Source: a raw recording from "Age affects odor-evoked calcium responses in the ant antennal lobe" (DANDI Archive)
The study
The authors image calcium in the antennal lobe of living clonal raider ants (Ooceraea biroi) and ask whether odour coding differs between young, nurse-like workers (about two weeks old) and older, forager-like workers (about two months old). Ants receive five general odorants or two alarm pheromones at 3% or 48% in paraffin oil, or the oil alone.

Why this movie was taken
It is one of many recordings in that collection, not chosen for what it shows. An 18-day-old worker (line B; ie1-DsRed, ObirOrco-QF2, 15xQUAS-GCaMP6s) gets 48% 3-hexanone, a general odorant, from 2.4 to 7.4 s by the caption (the metadata say triggered at 3 s). GCaMP6s reports calcium in Orco-positive sensory axons in the glomeruli. Right lobe; up is lateral, right anterior, though the picture may be rotated or mirrored. Top: mean of 4 planes, 25-70 µm deep; bottom: 4 planes, 85-130 µm. Left: fluorescence, contrast set separately per row. Right: dF/F against the first 3 volumes (dark grey no change, brighter a rise, black a fall). 40 volumes, 1.21 s apart, 0-47.18 s; 0.385 µm per pixel. Only 8 of 33 planes are used, aligned in x and y only; depth shifts can cause flicker or mottling, and bleaching slow dimming.

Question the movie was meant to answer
Does calcium in the glomeruli change around the odour pulse, where, and with what time course?

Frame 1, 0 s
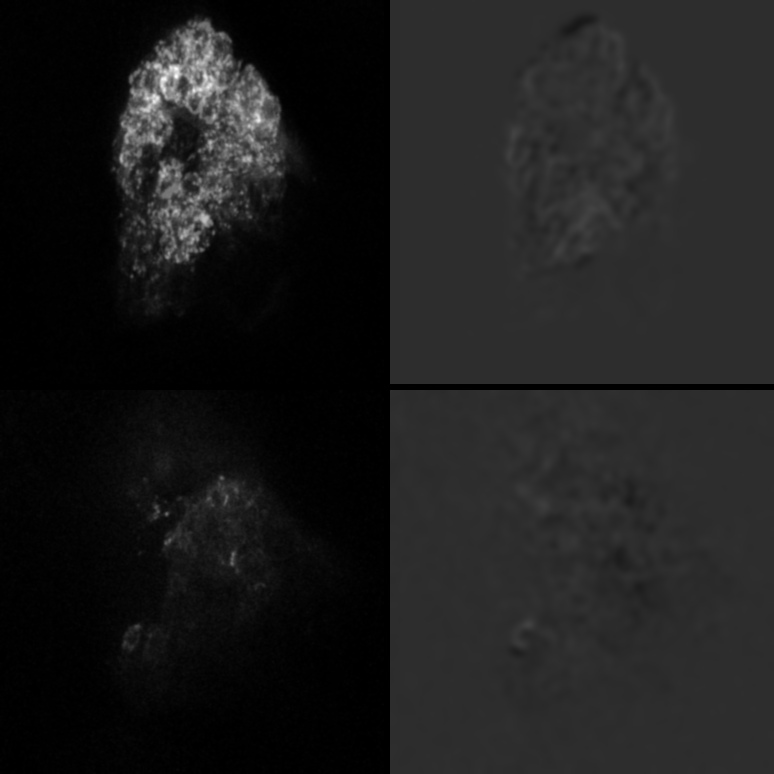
The right antennal lobe is at rest, its sensory axons waiting for odour. Olfactory sensory neurons in the antenna pair an odorant receptor with the co-receptor Orco, and in insects generally axons carrying the same receptor converge on the same glomerulus; clonal raider ants have about 500. Odour opens these receptor channels, the neurons fire, and calcium enters their axon terminals, where it drives transmitter release onto projection neurons and local interneurons. GCaMP6s sits only in the Orco-positive axons, so this movie reads the lobe's input, not its output. The 3-hexanone pulse will test which glomeruli this young worker's receptors recruit, and for how long.

In the shallower planes the axon terminals fill tightly packed, speckled glomeruli around an unlabelled core, probably neuropil or tracts without Orco axons. Deeper, labelled terminals are sparse and dim, with one small ring-shaped glomerulus standing apart; light loss with depth probably contributes. This resting glow mixes reporter abundance with baseline calcium, so brighter glomeruli need not be more active. No glomerulus rises as a whole in dF/F, as expected for a volume that is part of its own baseline; the paired light and dark rims, including at that deep ring, suggest slight tissue movement.

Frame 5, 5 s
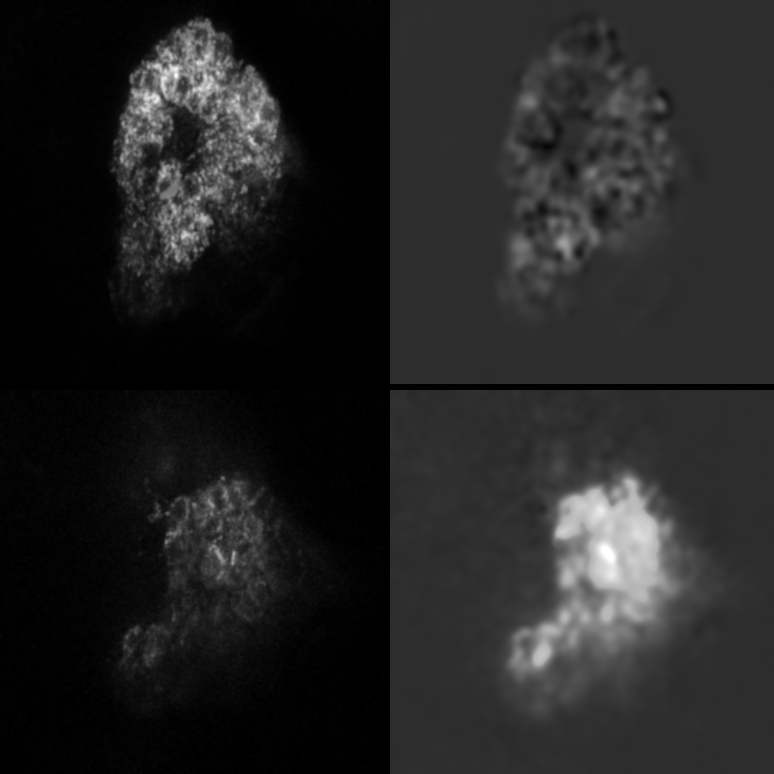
The first odour-evoked calcium appears within about a second of the nominal onset. By 3.6 s, sensory axons in a few compact, glomerulus-sized patches of the deep lobe brighten, the strongest on the anterolateral side, while their neighbours change little. This is what a receptor-specific input would look like: neurons whose receptors bind 3-hexanone fire, and calcium enters their terminals.

By 4.8 s nearly all the labelled deep neuropil has risen, to about twice its resting signal on average, and the strongest rise has moved to the central early patch. Strong odour probably recruits more weakly tuned receptors. Faint glomerular outlines already present at rest brighten in place, as calcium would make them. The shallow glomeruli break into fine light and dark mottling, a sign of some tissue movement, but the texture changes no more here than between volumes before the odour, when the deep lobe stayed at baseline. In another trial of this ant with the same odour, the deep rise appears in much the same places at the same time; in its ethanol trial a larger jolt brings no rise. The broad deep rise is therefore probably mostly calcium.

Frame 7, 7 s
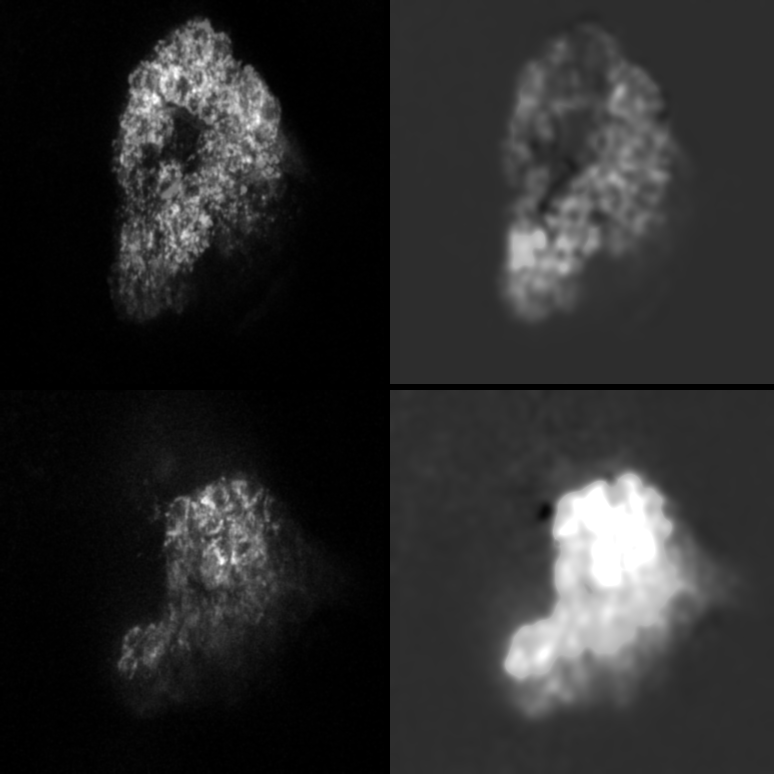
Signal from the sensory terminals keeps climbing while 3-hexanone is still on, as expected if receptor neurons go on firing and calcium builds up in their axons, with GCaMP6s lagging behind. Deep in the lobe, the labelled neuropil averages about four times its resting signal, and the strongest rise spreads from the central patch through neighbouring glomeruli to the lateral edge until the dF/F display saturates. The small ring-shaped glomerulus brightens less than the glomeruli that appear just beside and below it, so input probably differs between neighbours. The shallow mottling becomes mostly a rise, while the core stays near baseline. One compact patch, directly above that ring, grows stepwise to nearly three times its resting signal, so it is the best shallow candidate for odour-evoked input.

Tissue movement adds to this picture. A beaded labelled process beside the deep lobe fades to a black dF/F spot, so the lobe is probably drifting through the planes. The deep recruitment itself is unlikely to be drift: this ant's other 3-hexanone trial shows it in much the same places, and its ethanol trial shows no rise.

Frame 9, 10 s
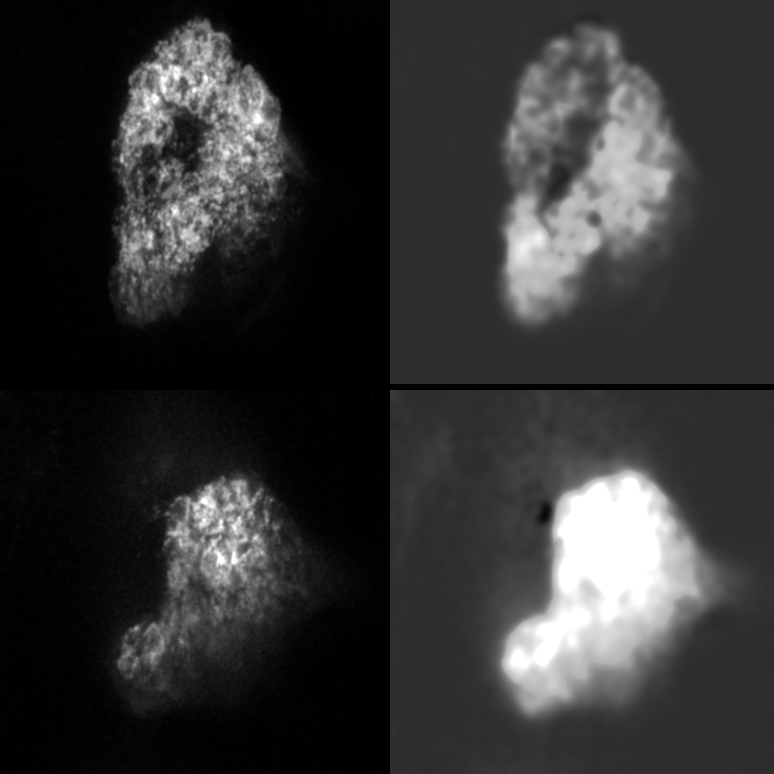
The sensory axons have not begun to recover although 3-hexanone should have stopped at 7.4-8 s: their GCaMP6s signal is still climbing at 9.7 s. Slow indicator decay alone would prolong a signal but not raise it, so calcium was probably still high, perhaps from odour lingering around the antenna or slow shut-off of the receptor neurons. In flies, strong odour pulses likewise leave olfactory sensory neurons firing after the pulse (PMC4994068). Any delay in odour delivery would also shift the true offset later.

In the shallow lobe, the rise spreads over two successive volumes and becomes uneven. The compact patch strengthens and merges with its neighbours, and the glomeruli on the medial and anterior side of the core fill from mottle into a nearly continuous rise, while the lateral and posterior side lags. That regional difference would suit unequal receptor input. Deep in the lobe, the dF/F display saturates more widely, but the fluorescence itself is below its ceiling and still rising, to more than six times rest on average.

Movement still contributes: texture around the shallow core has changed, and neuropil just behind the core dips slightly below baseline.

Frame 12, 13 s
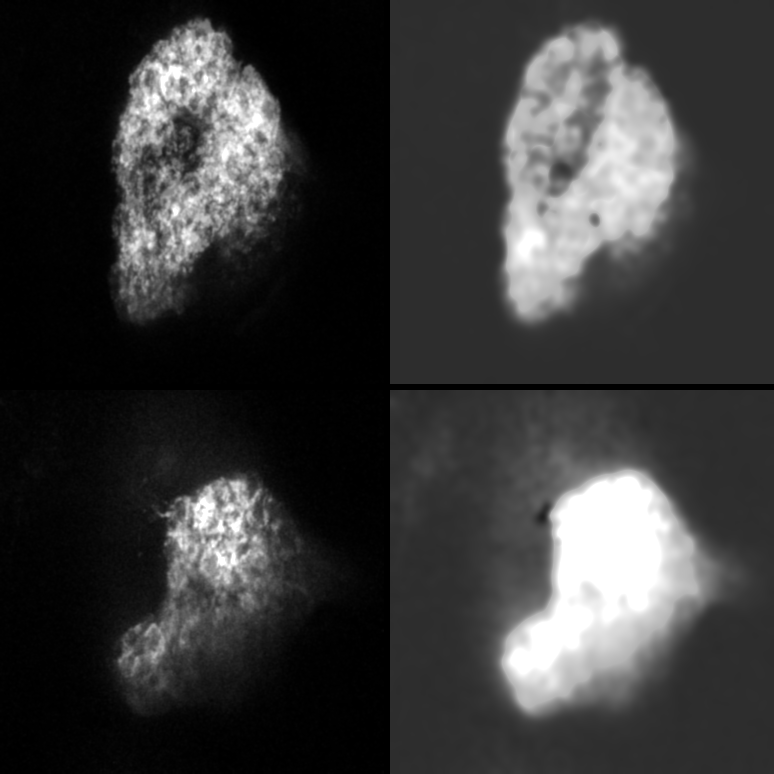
The sensory axons' GCaMP6s signal reaches a plateau at both depths, about five seconds after the nominal odour offset, and now covers almost the whole shallow lobe. The lagging lateral and posterior glomeruli catch up mainly by 12 s, then change little to 13 s. The compact patch remains the strongest site in the upper glomeruli, so its receptor neurons may be well tuned to 3-hexanone. Deep in the lobe, the dF/F display is saturated, but fluorescence levels off at nearly eight times rest, so calcium entry and clearance are probably close to balance.

A late, nearly lobe-wide shallow rise is hard to explain by receptor tuning alone. In this ant's other 3-hexanone trial, the compact patch and the deep lobe rise strongly, but only about a quarter of the shallow lobe clears a 30% rise and the lateral glomeruli barely change. Lingering 48% odour could recruit weak receptors more in one trial than another, but movement probably contributes here: labelled texture creeps into the shallow core, shrinking it. The dF/F deficit beside the deep lobe lightens as a thin process appears at the lobe edge, while the resting beads stay faded, so the tissue is still drifting, not moving back.

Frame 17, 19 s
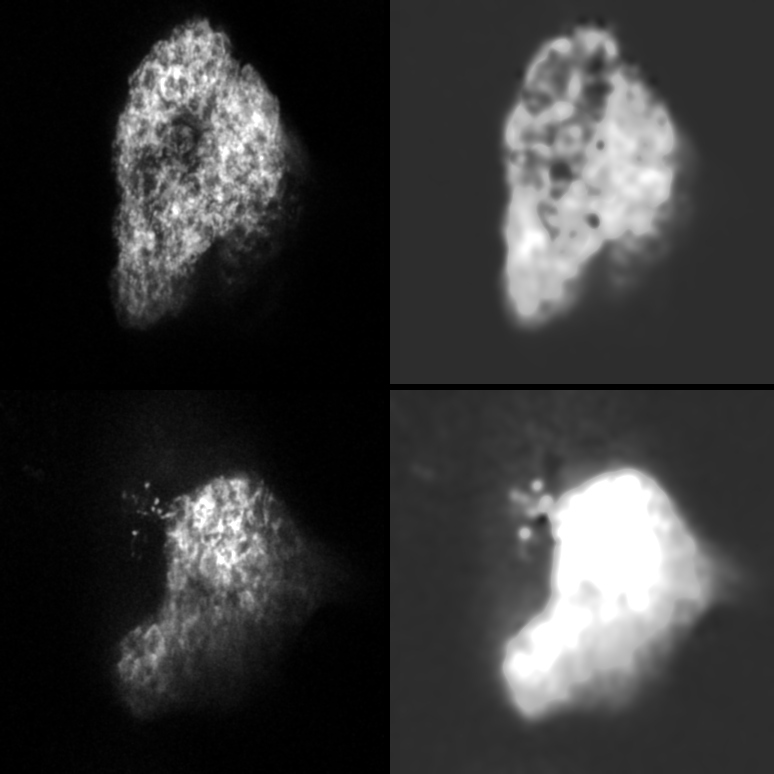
The sensory axons stay far above baseline about 11 s after nominal odour offset, but the shallow rise has stopped climbing and starts to come apart. The lateral glomeruli and those around the core lose signal in patches, most clearly from 17 to 19 s, while the anterior side and the compact patch hold up better. The patch softens slightly and now runs into a raised strip along the posterior edge. Calcium clearance from weakly driven terminals could begin this way, but whole glomeruli should then dim together. Instead, fine holes and rings appear, as expected if shifting glomerular borders are compared with their old positions.

Beside the deep lobe, labelled beads, probably axon varicosities, emerge from 15 s and multiply where only a fainter cluster lay at rest, next to the remaining dF/F deficit. Drift into the planes explains this better than calcium. The dF/F display stays saturated deep in the lobe, but its fluorescence peaks near 14-15 s and then slips by only a few per cent. Terminal calcium is therefore probably being held up well beyond the pulse, while drift reshapes the shallow pattern.

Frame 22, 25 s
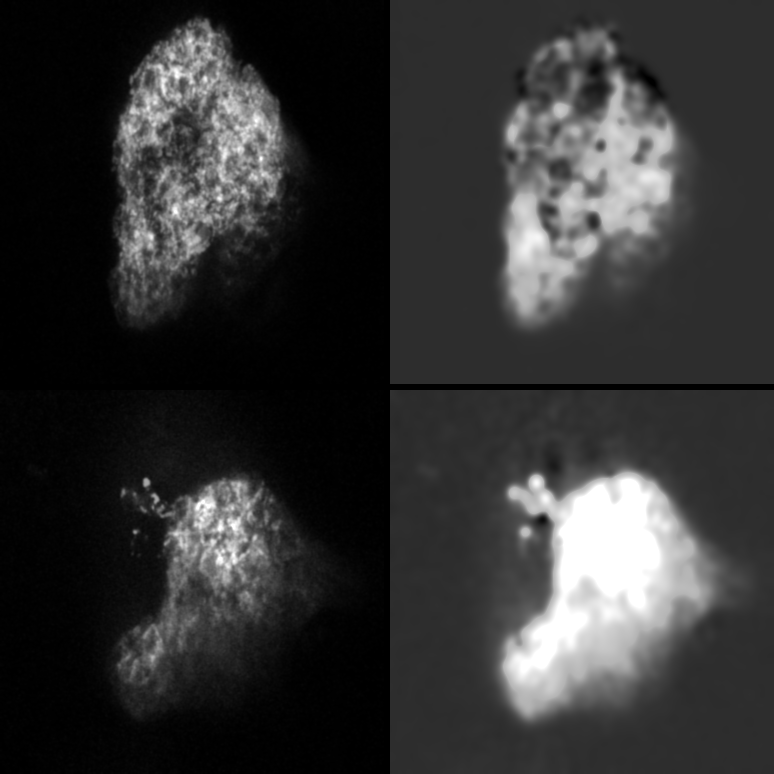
The sensory axons are now losing signal at both depths, about 15 s or more after nominal odour offset, so part of the calcium load may at last be clearing. Deep in the lobe, the mean rise has fallen by nearly a fifth since 19 s, and the saturated zone shrinks from its margins between 22 and 25 s while its centre stays saturated. That would suit weaker terminals falling below the display ceiling first. Extrusion and GCaMP6s unbinding normally take seconds, so calcium entry probably continued well after the pulse.

The shallow rise erodes around the core, then within the anterior glomeruli that had held up. The compact patch and its posterior strip decline least, keeping this the best shallow candidate for strong input. Movement still shapes the pattern: holes stay smaller than glomeruli, and the anterolateral rim falls below baseline. Inhibition of those axons could cause that dip, but a shifting border or bleaching fits a thin rim better. Beside the deep lobe, the beads join into a branching process, probably an axon drifting into the planes. The ring-shaped glomerulus fades faster than its neighbours, and a notch opens in the dF/F rise over its rim, so drift may be carrying it out of the planes.

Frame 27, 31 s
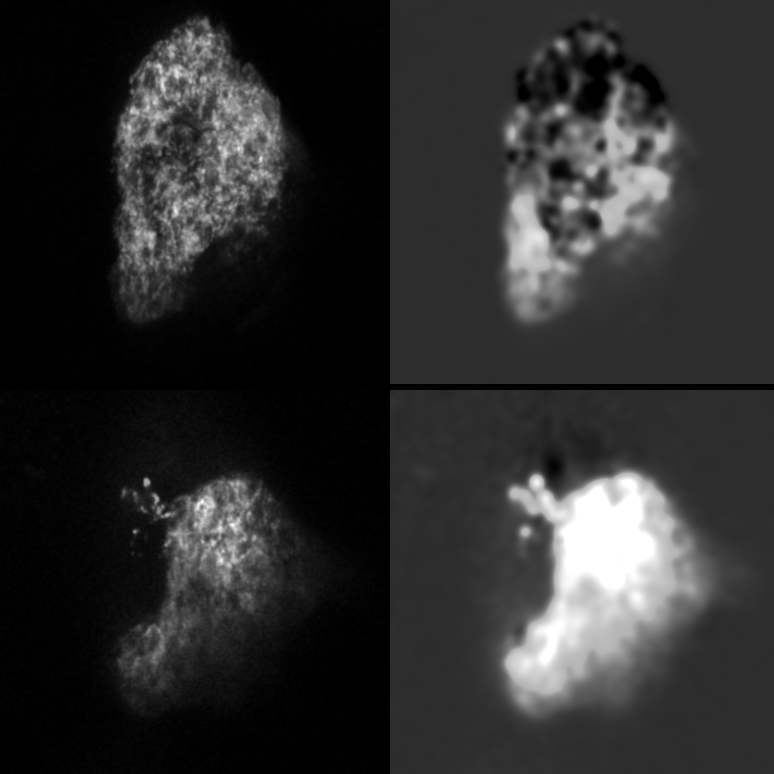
The sensory axons keep losing signal slowly and steadily at both depths, now more than 20 s after nominal odour offset. Deep in the lobe, the saturated centre contracts further and the medial and anterior margins fade. The branching axon beside it hardly moves, so drift has probably slowed, making calcium clearance a better explanation here than before, though bleaching could add to the loss.

In the shallow lobe, the existing holes mostly stay in place and deepen, as if general dimming were acting on a pattern set by earlier movement. The compact patch and a block of anteromedial glomeruli stay raised longest, which would suit stronger receptor input. Much of the lateral lobe now falls below baseline, so the thin-rim argument I used at 25 s no longer holds. Reduced resting activity after strong odour is possible, but bleaching or a lasting depth shift could do the same. Faint neuropil at the anteromedial edge also fades, so some drift may continue.

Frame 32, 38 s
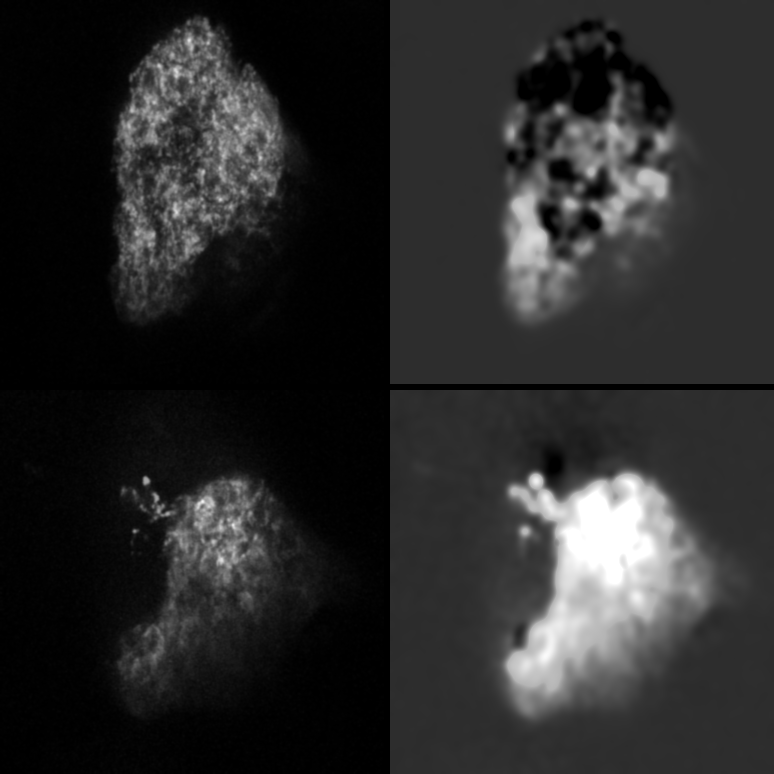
The sensory axons continue their slow decline about 30 s after nominal odour offset, and the shallow sites that had stayed raised together now separate. The anteromedial block breaks up and keeps only a small raised remnant at its anterior edge, while the compact patch softens but keeps most of its area. Its terminals may have received the strongest or longest input, although the block no longer supports the shared persistence I suggested at 31 s.

Deep in the lobe, the saturated centre becomes smaller and ragged, yet the labelled neuropil still averages about four times rest. Other 3-hexanone trials, in this ant and two others, show the same slow deep decline, so lasting calcium is more likely than a depth shift alone. GCaMP6s normally clears within seconds once entry stops, so odour or receptor activity probably lingers. The ring-shaped glomerulus is an exception: its rim drops to about baseline while the glomeruli below it stay bright, as drift out of the planes could explain.

The lateral shallow deficits deepen and join. The same region dims by about a quarter in this ant's ethanol trial, without any preceding rise, so bleaching and drift explain this loss better than an after-effect of 3-hexanone.

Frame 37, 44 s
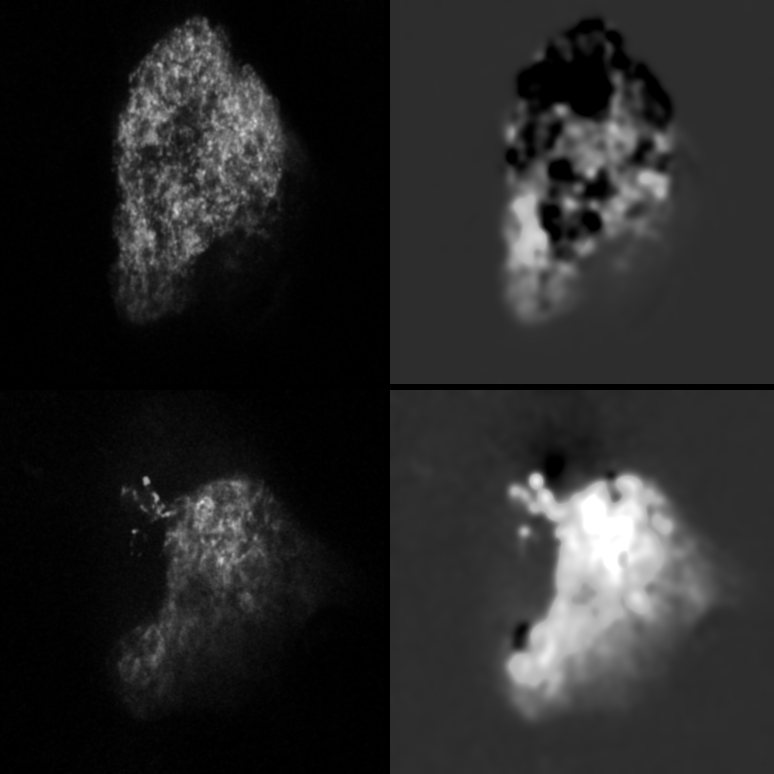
The sensory axons lose more GCaMP6s signal about 36 s after nominal odour offset, and deep in the lobe the fall is gradual. The saturated centre shrinks volume by volume from 38 to 42 s, with notches opening in it, then pauses; mean signal slips steadily from about four times rest to under three and a half. A gradual fall is what slow calcium clearance, with some bleaching, would give. The lateral shallow deficits also merge over several volumes, with an uneven jump at 40-41 s that partly reverses, so a small depth shift probably rides on a slower loss. The branching axon stays in place, but beads averaged over several planes can hold their position while tissue shifts in depth.

As the deep signal falls, rounded patches stand out along its anterior margin. One lies within a few micrometres of a patch that brightened first at 3.6 s, which would suit well-tuned input, although drift could also bring such glomeruli into view. The ring-shaped glomerulus has meanwhile sunk to baseline, its rim now dark in dF/F. In the shallow lobe, the compact patch persists at more than three times rest, while the anterior remnant shrinks further.

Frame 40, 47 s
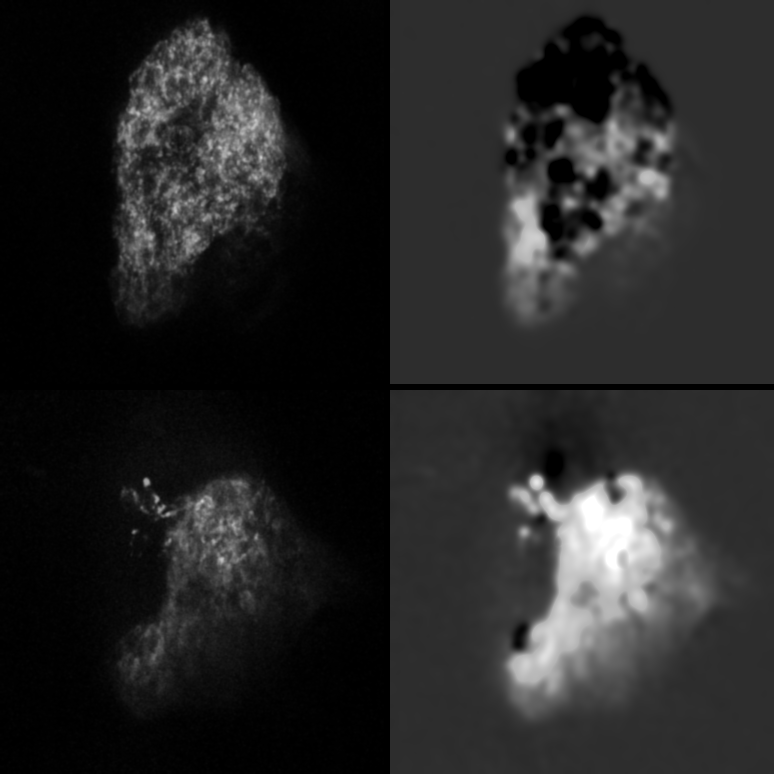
The sensory axons still have not returned to their starting state about 39 s after nominal odour offset, as the recording ends. Deep in the lobe, signal remains about three times rest, the saturated centre keeps contracting and has nearly split in two, and the compact shallow patch narrows but stays raised. The lateral shallow deficit extends toward the lobe's tip.

One rounded patch on the deep anterior margin shrinks and breaks up, so it gives little support for longer-lasting input there. A dark gap opens beside the branching axon, a sign that the tissue is still shifting slightly.

Calcium in sensory terminals very probably rose soon after odour onset: the early deep patches, the broad deep rise that followed and the compact shallow patch all recur in another 3-hexanone trial of this ant and are absent from its ethanol trial. The slow deep decline recurs too, so it is unlikely to be drift alone. The lobe-wide shallow rise does not recur there, and lateral loss also occurs with ethanol; these owe more to movement and bleaching. Paraffin-oil trials and alignment in depth would still be needed to set the true size of the response.

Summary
Olfactory sensory neurons carry odour information from the antenna to glomeruli in the antennal lobe. Odour opens their receptor-Orco channels, they fire, and calcium entering their axon terminals raises GCaMP6s signal. At 0 s the shallow glomeruli glow around an unlabelled core, while the deep lobe is dim. At 3.6 s, a few glomerulus-sized deep patches brighten. By 4.8 s nearly all labelled deep neuropil has risen, and the signal keeps climbing after the nominal odour offset to a plateau at 12-15 s, nearly eight times rest. The shallow rise, strongest in a compact posterior patch, covers almost the whole lobe by 12-13 s and breaks up from 17-19 s. The deep signal then declines slowly, halving its rise by about 33 s. At 47 s the deep lobe and the compact patch remain at about three times rest, but much of the lateral shallow lobe lies below baseline.

Tissue movement accompanied this sequence: labelled texture entered the core, and a beaded axon appeared beside the deep lobe. The shallow changes therefore mix calcium, depth shift and probably bleaching.

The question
Yes for the deep lobe and one shallow patch. Sensory terminals respond within about a second of the nominal onset, first in a few deep patches (3.6 s), then across the deep lobe (4.8 s) and in the compact posterior shallow patch (clear by 6-7 s). Another 3-hexanone trial of this ant shows the same sites and onset, and two other ants also show a large deep rise. This ant's ethanol trial, despite a larger jolt, and another ant's 3% propionic acid trial show no such rise.

The response outlasts the pulse: it peaks 5-7 s after nominal offset and decays over tens of seconds, also in the other 3-hexanone trials. That is too slow for GCaMP6s decay alone, so odour or receptor activity probably lingers. The size is less certain. The deep rise is about three times larger than in this ant's other trial, and the lobe-wide shallow rise does not recur there, so drift may add to both. None of the trials compared here is an oil-only control.

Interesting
1. The compact shallow patch lies directly above the deep ring-shaped glomerulus, and both rise early, here and in the ant's other 3-hexanone trial. The ring rises less and is back at baseline by 47 s, while the patch stays raised, so they are more likely neighbours than one tall glomerulus, unless the ring drifted out of the planes. Confidence is high that the patch received input, low on the link. All 33 planes, aligned in depth, and trials at 3% and 48% would test this.

2. A branching, beaded, Orco-positive process appears outside the deep lobe from 15 s and stays. It could be an incoming axon or a branch bound for another region. I am fairly confident that it is an axon, but not of its target; drift explains its appearance better than calcium. Tracing it in fixed tissue, and imaging with a calcium-insensitive label, would separate these.

3. The lateral shallow glomeruli fall below baseline (by more than a third at 47 s) while the deep lobe stays raised. Presynaptic inhibition of sensory terminals, known in flies (PMC4994068), could lower terminal calcium, but the same region loses about a quarter of its signal in the ethanol trial, so bleaching plus depth shift is likelier. Oil-only trials and GABA-receptor blockers, with depth correction, would test it.

